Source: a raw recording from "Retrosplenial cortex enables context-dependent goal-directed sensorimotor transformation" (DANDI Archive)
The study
Thirsty head-fixed mice can earn water by licking within 1 s of a brief single-whisker deflection, but only during one of two alternating background noises; licking after a tone is always rewarded. The authors ask how context changes cortical activity flow from sensation to movement.

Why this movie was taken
It is one of many sessions combining imaging with a blue laser aimed at one site per trial, to excite inhibitory neurons (VGAT-ChR2, inferred). Awake mouse; left dorsal cortex through cleared skull, widefield jRGECO1a, brighter with more population calcium; no single cells. One dF/F panel, -3.1% (black) to +12.1% (white), minus each pixel's 25th percentile; no haemodynamic, motion or bleaching correction. Anterior right, lateral up, midline along bottom; top right corner outside brain. Pixels 27.8 µm; 0.1 s per frame (5 averaged), 0-19.9 s. Four 5 s trials are joined, so the picture jumps at 5, 10 and 15 s. All in brown noise (whisker unrewarded), no lick responses recorded; other movements unlisted. No stimulus at 1 and 6 s, tone 11 s, whisker 16 s; 1 s laser from each: (x 94%, y 74%), control site off left edge, (61,31), control site. Laser light can cause a bright artefact; blood volume also alters brightness. Approximate atlas positions: whisker S1 (36,42), auditory (26,18), tongue/jaw S1 (61,41), whisker motor (70,81), retrosplenial (43,90).

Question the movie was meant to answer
Does cortical fluorescence change around each laser period or stimulus, where, and how do the trials differ?

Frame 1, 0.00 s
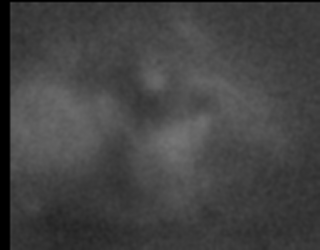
The dorsal cortex of this awake mouse is in ongoing, patchy spontaneous activity one second before the first laser period. jRGECO1a pools calcium from many neurons and their processes, so each patch reports a population rather than single cells. Signal is modestly raised, by a few percent at most, over posterior cortex, probably visual areas, and over a central patch medial to tongue/jaw S1, probably limb or trunk somatosensory cortex. A smaller spot lies anterolateral to whisker S1, and a faint arc runs into frontal cortex. Retrosplenial cortex and the strip just anterior to whisker S1 are lower. Posture, movement or arousal could produce this pattern, and blood volume may contribute.

Normally, whisker deflection reaches S1 through brainstem and thalamus, and S1 excites whisker motor cortex; tones reach auditory cortex. Frontal and tongue/jaw areas help turn these inputs into licking. In brown noise the whisker goes unrewarded, so its signal should not end in a lick. The laser tests which areas matter: if VGAT neurons carry ChR2, blue light makes them release GABA and silences nearby excitatory cells. This first trial has no stimulus and targets far anterior frontal cortex, so it should isolate the laser's own effect.

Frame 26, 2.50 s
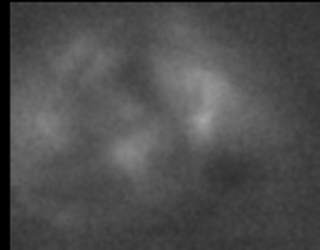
Strong spontaneous waves of population activity sweep sensorimotor cortex, and during the laser a patch of medial frontal cortex stays quiet while the rest keeps cycling. Before the laser, tongue/jaw S1 is active by 0.2-0.3 s, whisker and snout S1 reach about 10% dF/F at 0.5-0.6 s with a weak medial frontal partner, and tongue/jaw S1 with lateral frontal cortex peaks near 12% at 0.9 s. With no laser or stimulus yet, self-generated whisker or orofacial movement, or an internal fluctuation, probably drives this.

During the laser, medial frontal cortex just behind the anterior target falls below baseline at 1.1 s and stays there in every frame to 1.9 s. Its whisker motor side recovers by about 1.7 s, while the part nearer the target stays low longer. GABA release from excited VGAT neurons probably causes this sustained, local loss; in other work such inhibition spreads about a millimetre as excitation is withdrawn from the surround [PMC6892606]. Tongue/jaw S1 is not silenced: it dips at 1.1 s, climbs back to about 10% at 1.5 s and fades only at 1.7 s. No bright light artefact appears at the target, where fluorescence hardly varies, probably because it lies at the edge of usable signal. One trial still cannot prove silencing.

Whisker S1 rises from 1.9 s to about 10% at 2.0 s, too early for rebound after laser offset, and tongue/jaw S1 returns at 2.4 s. Medial frontal signal is back at baseline by 2.1-2.2 s.

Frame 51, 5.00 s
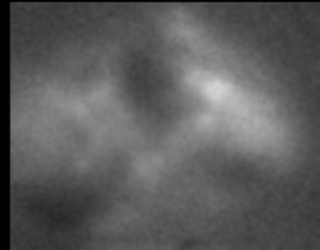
Whisker S1 and whisker motor cortex become active together twice after the laser, without a delivered whisker stimulus, and orofacial cortex takes its turn between them. At 2.9 s whisker S1 reaches roughly 10% dF/F, with a weaker focus in whisker motor cortex. By 3.0 s activity has passed forward into tongue/jaw S1 and lateral frontal cortex, which reach about 9% at 3.1 s and return with snout S1 at 3.4 s. Whisker S1 and its frontal partner come back at 4.2 s. Self-generated whisking or contact followed by mouth movement is a probable cause, consistent with the known S1-to-motor projection, but these frames cannot show which of whisker S1 and motor cortex leads.

Between these episodes, at 3.8 s, and again at 4.4-4.5 s, tongue/jaw S1 and lateral frontal cortex fall close to the bottom of the scale; posterior, probably visual, cortex is raised at 3.8 s. Orofacial cortex therefore makes deep losses and recoveries nearly 2 s after laser offset. Medial frontal cortex by contrast falls only slightly and briefly here, so these swings do not reproduce its loss during the laser.

At 5.0 s the second trial begins, so its state does not follow on from the end of trial one. Tongue/jaw S1 and lateral frontal cortex are already strongly active a second before the laser, perhaps reflecting orofacial movement. Whisker S1 and posterior cortex are moderately raised, while a gap anterolateral to whisker S1 is low.

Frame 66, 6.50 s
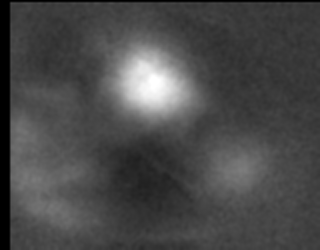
Sensorimotor cortex keeps cycling with the laser at the off-cortex control site, but cortex nearest that site dims as the laser comes on. Before laser onset, whisker S1 and whisker motor cortex are active together at 5.2 s, repeating trial one's pairing. At 5.6-5.7 s a broad wave fills posterior cortex and the central patch, probably limb or trunk S1, both reaching roughly 8-10% dF/F; by 5.8 s the central patch dominates, perhaps as the mouse shifts posture.

A focus just anterolateral to whisker S1, probably anterior whisker or snout S1, grows from 5.8 s and reaches the top of the scale at 6.0 s. Its activity shifts into neighbouring tongue/jaw S1 at 6.1 s and fades by 6.2 s. The facial focus returns at 6.3 s, and by 6.5 s it is strong with a weaker frontal focus lateral to the whisker motor position, while the central patch falls low. Facial movement could drive this; such fast reversals are unlikely to be blood volume alone.

Posterolateral cortex around the auditory position falls from 2-4% before the laser to about baseline at 6.1 s and stays there. Blue light may be reaching the nearby cortical edge and exciting inhibitory neurons, since stray light can do so more than 1 mm from a beam [PMC6892606]. The control site is therefore perhaps not neutral locally. Posterior, probably visual, cortex peaks again at 6.2 s and fades by 6.4 s; it was just as active at 5.6-5.7 s, so this need not be a response to seeing the light.

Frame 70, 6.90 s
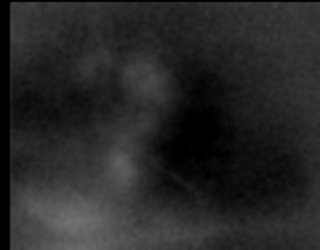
Activity passes from snout or anterior whisker S1 into tongue/jaw S1, then to a central and a posteromedial population, while the laser remains on the off-cortex control site. The facial focus saturates at 6.6 s and spreads forward into tongue/jaw S1, with a weaker frontal partner, and is still strong at 6.7 s. The central patch, probably limb or trunk S1, starts to recover at 6.6 s and is clear by 6.7 s. At 6.8 s activity spreads broadly behind it and peaks in posteromedial cortex, probably retrosplenial and medial visual. A shift from facial to body movement could recruit these areas in turn, since retrosplenial cortex follows locomotion and arousal in other work. Posterolateral cortex near the control site remains much lower than before the laser.

By 6.9 s nearly the whole cortex is dimmer, and a region from medial to tongue/jaw S1 into frontal cortex reaches the bottom of the scale. So abrupt and widespread a loss differs from trial one's confined frontal dimming, which lasted the whole laser period, so it is not a fair control for it. The fall within 0.1 s is also fast for jRGECO1a, whose signal took about 0.4 s to halve in visual cortex [PMC4846379], so brain motion may contribute.

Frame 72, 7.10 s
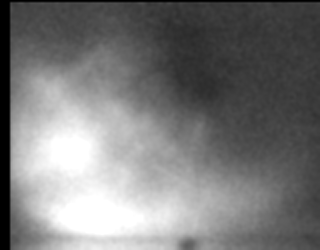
Medial and posterior cortex activate strongly as the control-site laser ends. Around laser offset at 7.0 s, retrosplenial cortex brightens first along the midline, with a weaker arc through whisker motor cortex into frontal cortex. By 7.1 s it reaches the top of the scale, along with a separate posterior focus, probably visual cortex. Signal spreads more weakly into whisker S1 and central somatosensory cortex, while tongue/jaw S1 and lateral frontal cortex stay low.

The two posterior peaks fit a visual response to the light going off, relayed through thalamus to visual cortex and on to retrosplenial cortex. However, retrosplenial leads here and was already active at 6.8 s, so arousal or body movement could drive the same pattern. The other control-site trial can test whether it is locked to offset. Posterolateral cortex near the control site regains signal only at 7.1 s, so local release from inhibition is possible there, with rebound known from other work [PMC6892606]. The wave's medial peaks lie far from that edge, however, and the rise is too fast for blood volume alone.

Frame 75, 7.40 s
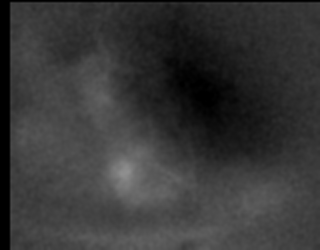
Posterior cortex finishes a brief wave of activity that passes from the midline outward, then quiets within about 0.2 s. By 7.2 s retrosplenial cortex is already declining, while the probable visual focus still saturates the scale and signal strengthens toward whisker S1. Retrosplenial cortex therefore both leads and fades first, which makes a simple visual-to-retrosplenial relay of light offset less likely and favours movement or an arousal-linked wave, though a visual contribution remains possible.

By 7.3 s both peaks have merged into a lower plateau, and by 7.4 s it has almost gone. A small medial focus, probably trunk S1 or adjacent parietal cortex, outlasts it, with weak signal near whisker S1 and in whisker motor cortex. Tongue/jaw S1 and neighbouring frontal cortex sink to the bottom of the scale 0.4 s after a laser that targeted no cortex. Local inhibition probably helps end the wave, but so fast and wide a fall outpaces usual jRGECO1a decay, so brain motion may contribute.

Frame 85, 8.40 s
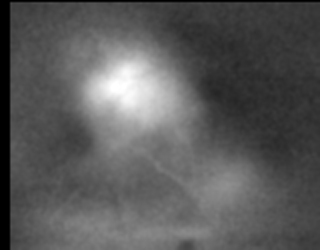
Whisker S1 and whisker motor cortex activate together twice more, though no whisker stimulus is delivered and the control-site laser ended at 7.0 s. At 7.6 s whisker S1 is strong, with weaker signal in whisker motor cortex; by 7.9 s both are low while posterior, probably visual, cortex is raised. At 8.4 s whisker S1 saturates the scale over a wider area reaching laterally and anteriorly, and a distinct whisker motor focus returns. Rising and falling together strengthens the case for a coupled pair, probably driven by self-generated whisking or contact, though which leads is still unresolved.

Between these episodes, the central patch, probably limb or trunk S1, takes over at 8.1 s, as at 5.8 s, perhaps with a postural shift. It persists more weakly at 8.2 s while surrounding cortex falls to the bottom of the scale. Local inhibition could sharpen that contrast, but the patch dims too, so motion may contribute. Tongue/jaw S1 stays low at 8.4 s, so the resurgence is selective.

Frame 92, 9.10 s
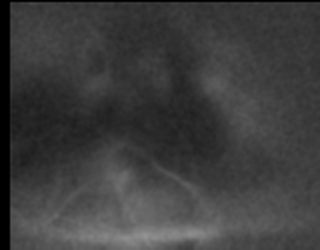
Whisker S1 reaches its strongest spontaneous burst so far, then activity shifts medially to the central patch, probably limb or trunk S1. Whisker S1 saturates the scale most widely at 8.5 s and stays high at 8.6 s. The whisker motor focus persists but remains much weaker, then is no longer distinct by 8.8 s, so the pair is coupled but not matched in strength. At 8.8 s only a small posterolateral remnant of whisker S1 remains bright, while the central patch is active.

This whisker-then-central order also occurred at 5.2 to 5.8 s and 7.6 to 8.1 s. The mouse may be whisking and then shifting its body, or activity may be spreading across the somatosensory map.

Posterior, probably visual, cortex falls as low as 2% below baseline at 8.9 s, and by 9.1 s central and lateral somatosensory cortex have quietened to about baseline or just below. A weak trunk or parietal signal survives beside a bright midline band, which could be retrosplenial activity or sinus blood and motion.

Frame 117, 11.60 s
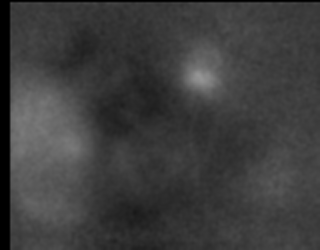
Orofacial cortex falls quiet under the third trial's laser, but the broad quieting around it had begun before the light, so it cannot be read as silencing. Before this, tongue/jaw S1 and lateral frontal cortex rise at 9.5 s, then the central patch at 9.9 s. The midline band and neighbouring vessels persist through these shifts, favouring blood or motion over retrosplenial activity. The new trial opens with tongue/jaw S1 and lateral frontal cortex near 10% dF/F at 10.1 s; snout S1 takes over at 10.3 s and reaches toward tongue/jaw S1 by 10.8 s. At 10.9 s, still before the laser, whisker, posterior and retrosplenial cortex drop to the bottom of the scale.

A compact signal sits on the laser target through the laser and stays almost constant. It is probably blue-light photoswitching of jRGECO1a, a calcium-independent brightening known in vitro [PMC4846379], rather than firing. Central and medial frontal cortex are lowest at 11.0-11.3 s and largely recover by 11.5 s with the laser on. Tongue/jaw S1 holds near baseline from 11.1 s instead of cycling, as inhibition or a pause in mouth movement could cause.

Auditory cortex brightens by about 2% in a small patch at 11.0-11.1 s, then fades by 11.2 s. This could be a brief tone response, although the patch had begun rising at 10.9 s and a similar one appeared without a tone at 1.0 s. Posterior, probably visual, cortex fluctuates widely, raised at 11.1 s, at the bottom of the scale at 11.4 s and raised again at 11.6 s, so it gives no steady response to the light.

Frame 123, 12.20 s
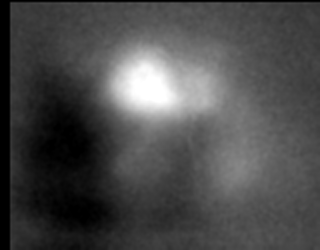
Snout or anterior whisker S1 erupts as the laser ends, after a deep quiet phase across central and frontal cortex. The loss starts at 11.8 s and bottoms at 11.9 s, then partly lifts by 12.0 s. Coming late in the laser period, and resembling the 6.9 s fall with no cortical target, it is poor evidence for direct silencing, and motion may contribute.

By 12.1 s the facial focus appears with the central patch, probably limb or trunk S1, which had already begun growing, and a frontal focus lateral to whisker motor cortex. By 12.2 s facial S1 saturates the scale while the central patch fades. Rebound beside the released target is possible, but this facial-frontal pairing also occurred at 6.5 s, so facial movement remains plausible.

The target's compact core disappears between 12.0 and 12.1 s, leaving broader signal there; this supports a laser-driven brightening. Posterior, probably visual, cortex drops to the bottom of the scale, further weakening the light-offset explanation for the 7.1 s wave.

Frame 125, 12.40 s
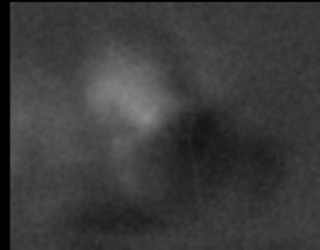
The burst in snout or anterior whisker S1 dies down within 0.2 s of its peak, and its frontal and orofacial partners go with it. Facial S1 drops out of saturation at 12.3 s, while a weaker arc still links tongue/jaw S1, near the released laser target, to frontal cortex. By 12.4 s that arc has gone, and cortex medial to tongue/jaw S1 and in frontal areas is low. The dim remnant now reaches back over whisker S1, probably because the anterior population quiets faster rather than because whisker S1 is newly recruited.

Signal near the target outlasts the laser by about 0.3 s, so it is not direct laser light. Brief rebound or facial movement could both explain it. Lateral frontal cortex dims again with no laser on, so short frontal dips like those of this trial do not require silencing.

Posterior, probably visual, cortex recovers from its deep low as facial S1 falls, while retrosplenial cortex stays low. Such rapid, opposite changes may include motion.

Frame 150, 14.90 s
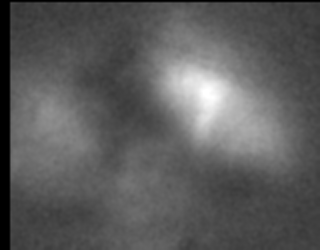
Orofacial cortex bursts twice after the laser, each time taking over from the facial map. Whisker and snout S1 rise again at 12.5 s, and by 12.6-12.7 s activity has spread forward into tongue/jaw S1, beside the released target, and lateral frontal cortex, peaking near 10% dF/F. At 12.8 s these are still strong, with a retrosplenial band, but by 13.1-13.2 s they have faded. Whisker S1 follows weakly at 13.6 s, then the central patch, probably limb or trunk S1, at 14.1 s. At 14.5 s a compact snout or anterior whisker S1 focus appears with its usual frontal partner while tongue/jaw S1 is low. It peaks at 14.6 s, activity moves into tongue/jaw S1 at 14.7 s, and by 14.9 s tongue/jaw S1 is close to the top of the scale.

The first burst could include rebound from inhibition, but the second, 2.9 s after laser offset, has nearly the same shape and the same facial-to-orofacial order, and resembles the pre-laser activity in trial one. Spontaneous face movement passing into chewing or tongue movement, without a recorded lick response, is therefore the more likely cause. A weak focus at the auditory position at 14.1 s comes about 3 s after the tone, too late for a direct response.

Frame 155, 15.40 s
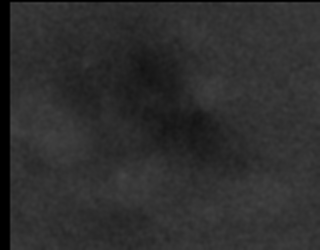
The fourth trial begins at 15.0 s, so its moderate activity is a new starting state and not the decay of trial three's orofacial burst. Facial and mouth maps again exchange activity before any stimulus or laser. Tongue/jaw S1 is weakly active with a frontal arc at 15.0 s; snout or anterior whisker S1 takes the lead at 15.1 s. Both are active as neighbouring foci at 15.2 s, with the frontal partner lateral to whisker motor cortex, and by 15.3 s tongue/jaw S1 dominates. Coordinated face and mouth movement is the probable driver. A faint midline band accompanies tongue/jaw S1 at 15.0 and 15.3 s, as at 12.8 s, from either retrosplenial activity or blood and motion.

By 15.4 s this network has fallen silent, with central sensorimotor cortex slightly below baseline. Local inhibition and fading input could end the bout, but so abrupt a drop may include motion. The coming whisker deflection will therefore meet a changing cortical state, so a response must be judged against it.

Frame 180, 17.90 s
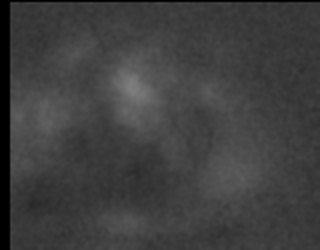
Whisker S1 gives a small, brief response as the whisker is deflected, then facial and orofacial cortex resume their spontaneous alternation. Tongue/jaw S1 and lateral frontal cortex burst at 15.6-15.7 s and again at 16.0 s, before and around the stimulus. At the whisker S1 position a compact focus appears in the 16.0 s frame, peaks at 16.1 s about 2% above its earlier level and is gone by 16.4 s. Its place and timing fit direct input through thalamus, and this mouse's other whisker trials show a similar local rise. Whisker motor cortex gains less than 1% with no distinct focus.

Snout or anterior whisker S1 then rises at 16.6-16.7 s without a clear partner and collapses by 16.8-16.9 s. It returns at 17.0-17.1 s together with a frontal focus just lateral to whisker motor cortex. These are separate bursts, so they do not show S1 leading motor cortex. Whisking, perhaps triggered by the stimulus, could cause them, but the same pairing arose without stimulation. By 17.5 s tongue/jaw S1 and lateral frontal cortex dominate, probably reflecting mouth movement, since no lick was recorded. By 17.9 s whisker/facial S1 and its partner return more weakly.

Posterolateral cortex beside the control site darkens through the laser, to about 3% below baseline at 16.8-17.0 s, and recovers within 0.3 s of offset. This repeats trial two, so light spilling onto the cortical edge probably recruits inhibition there. Visual and retrosplenial cortex show no surge at 17.1 s, which argues that trial two's 7.1 s wave was not locked to laser offset.

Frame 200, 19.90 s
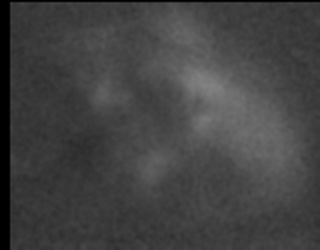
Facial and orofacial cortex keep alternating to the end of the whisker trial, so the 16.6 to 17.5 s sequence was no one-off response to the deflection. At 18.2 s snout and anterior whisker S1 nearly saturate the scale with a frontal partner just lateral to whisker motor cortex; by 18.6 s tongue/jaw S1 and lateral frontal cortex have taken over, peaking near 11% dF/F at 18.7 s. They fade at 18.9 s, return at 19.2-19.3 s and again, slightly stronger, at 19.8 s, before weakening in the last frame. Repeated face and mouth movement is the probable driver, with no lick recorded.

A compact population just medial to tongue/jaw S1, possibly lower-lip or forepaw S1, is still active at 18.9 s and stands out at 19.2 s. Whisker and central S1 then fall to roughly 2% below baseline, 2.2 s after the laser ended, so short losses of this depth do not require direct silencing. Competing inhibition may contribute, as may motion or blood. Against such large spontaneous cycles, the focal responses to whisker and tone are only one or two percent, and the laser's effects stand out mainly because they are local and last as long as the light; averaging many trials would be needed to measure them.

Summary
Sensory and motor maps in this awake mouse's cortex exchange activity through linked, changing patches, which jRGECO1a reports as pooled population calcium. Known pathways carry whisker input through thalamus to S1 and on to motor cortex; local inhibition probably helps end each burst.

In trial one, tongue/jaw S1 reached about 12% dF/F before the laser (0.9 s) and kept cycling during it (10% at 1.5 s), while medial frontal cortex beside the target stayed below baseline (1.1-1.9 s). In trial two, facial, central and posterior populations alternated, posterolateral cortex dimmed during the control-site laser, a retrosplenial-led wave peaked at 7.1 s and whisker S1 burst at 8.5 s. In trial three, a constant signal sat on the laser target (11.0-12.0 s), tongue/jaw S1 held near baseline, facial S1 erupted at 12.2 s, and orofacial cortex burst at 12.6 and 14.9 s. In trial four, whisker S1 gave a small focal response at 16.0-16.2 s, posterolateral cortex dimmed again, and facial and orofacial networks alternated to the end. Self-generated face, mouth and body movements probably drive much of this, with motion and blood volume contributing.

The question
Yes, but the target- and stimulus-linked changes are mostly small beside the spontaneous swings. Four stand out. First, trial one's medial frontal loss lies beside its target and fills 1.1-1.9 s; no other loss there lasts as long, and the brief dips at 4.5, 6.9 and 11.8-11.9 s do not match it, so local inhibition is probable. Second, posterolateral cortex dims during both control-site lasers (6.1-7.0 and 16.1-17.1 s), as it does in three more control-site trials from this mouse. Light spilling onto the cortical edge probably excites inhibitory neurons, as it can more than 1 mm from a beam [PMC6892606], so this site is an imperfect control. Third, trial three's compact signal on the target is probably calcium-independent photoswitching [PMC4846379]. The broad loss around it began at 10.9 s, before the laser, so it is not clear silencing; tongue/jaw S1's quiet at 11.1-12.0 s could be. Fourth, whisker S1 rises by about 2% with the deflection, as in other whisker trials. A weaker, less certain auditory rise accompanies the tone (11.0-11.1 s). One trial per condition cannot measure these effects.

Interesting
1. Whisker/facial S1 pairs with a medial frontal focus (2.9, 6.5, 8.4, 17.1 s), whereas tongue/jaw S1 pairs with lateral frontal cortex (12.7, 14.9, 18.7 s), and facial activity often passes into orofacial cortex within 0.1-0.2 s (2.9-3.1, 12.5-12.7, 14.6-14.8 s). They could be parallel sensorimotor loops that follow one another or compete. I am fairly confident of the pairing, less of competition. Face video and correlation maps after removing movement would test this.

2. The control-site laser seems to quiet nearby posterolateral cortex. Confidence is moderate to high that the dimming follows the light, lower that it is inhibition rather than an optical or visual effect; the calcium-insensitive tdTomato control showed at most a weaker local change. Moving the control beam farther away, or the same beam in mice without ChR2, would separate these.

3. Retrosplenial cortex leads and fades before the probable visual focus in the 7.0-7.4 s wave, which could mark arousal or locomotion. It does not recur at laser offset in trial four, so confidence is low. Pupil and body tracking, plus a haemodynamic reference channel, would test it.

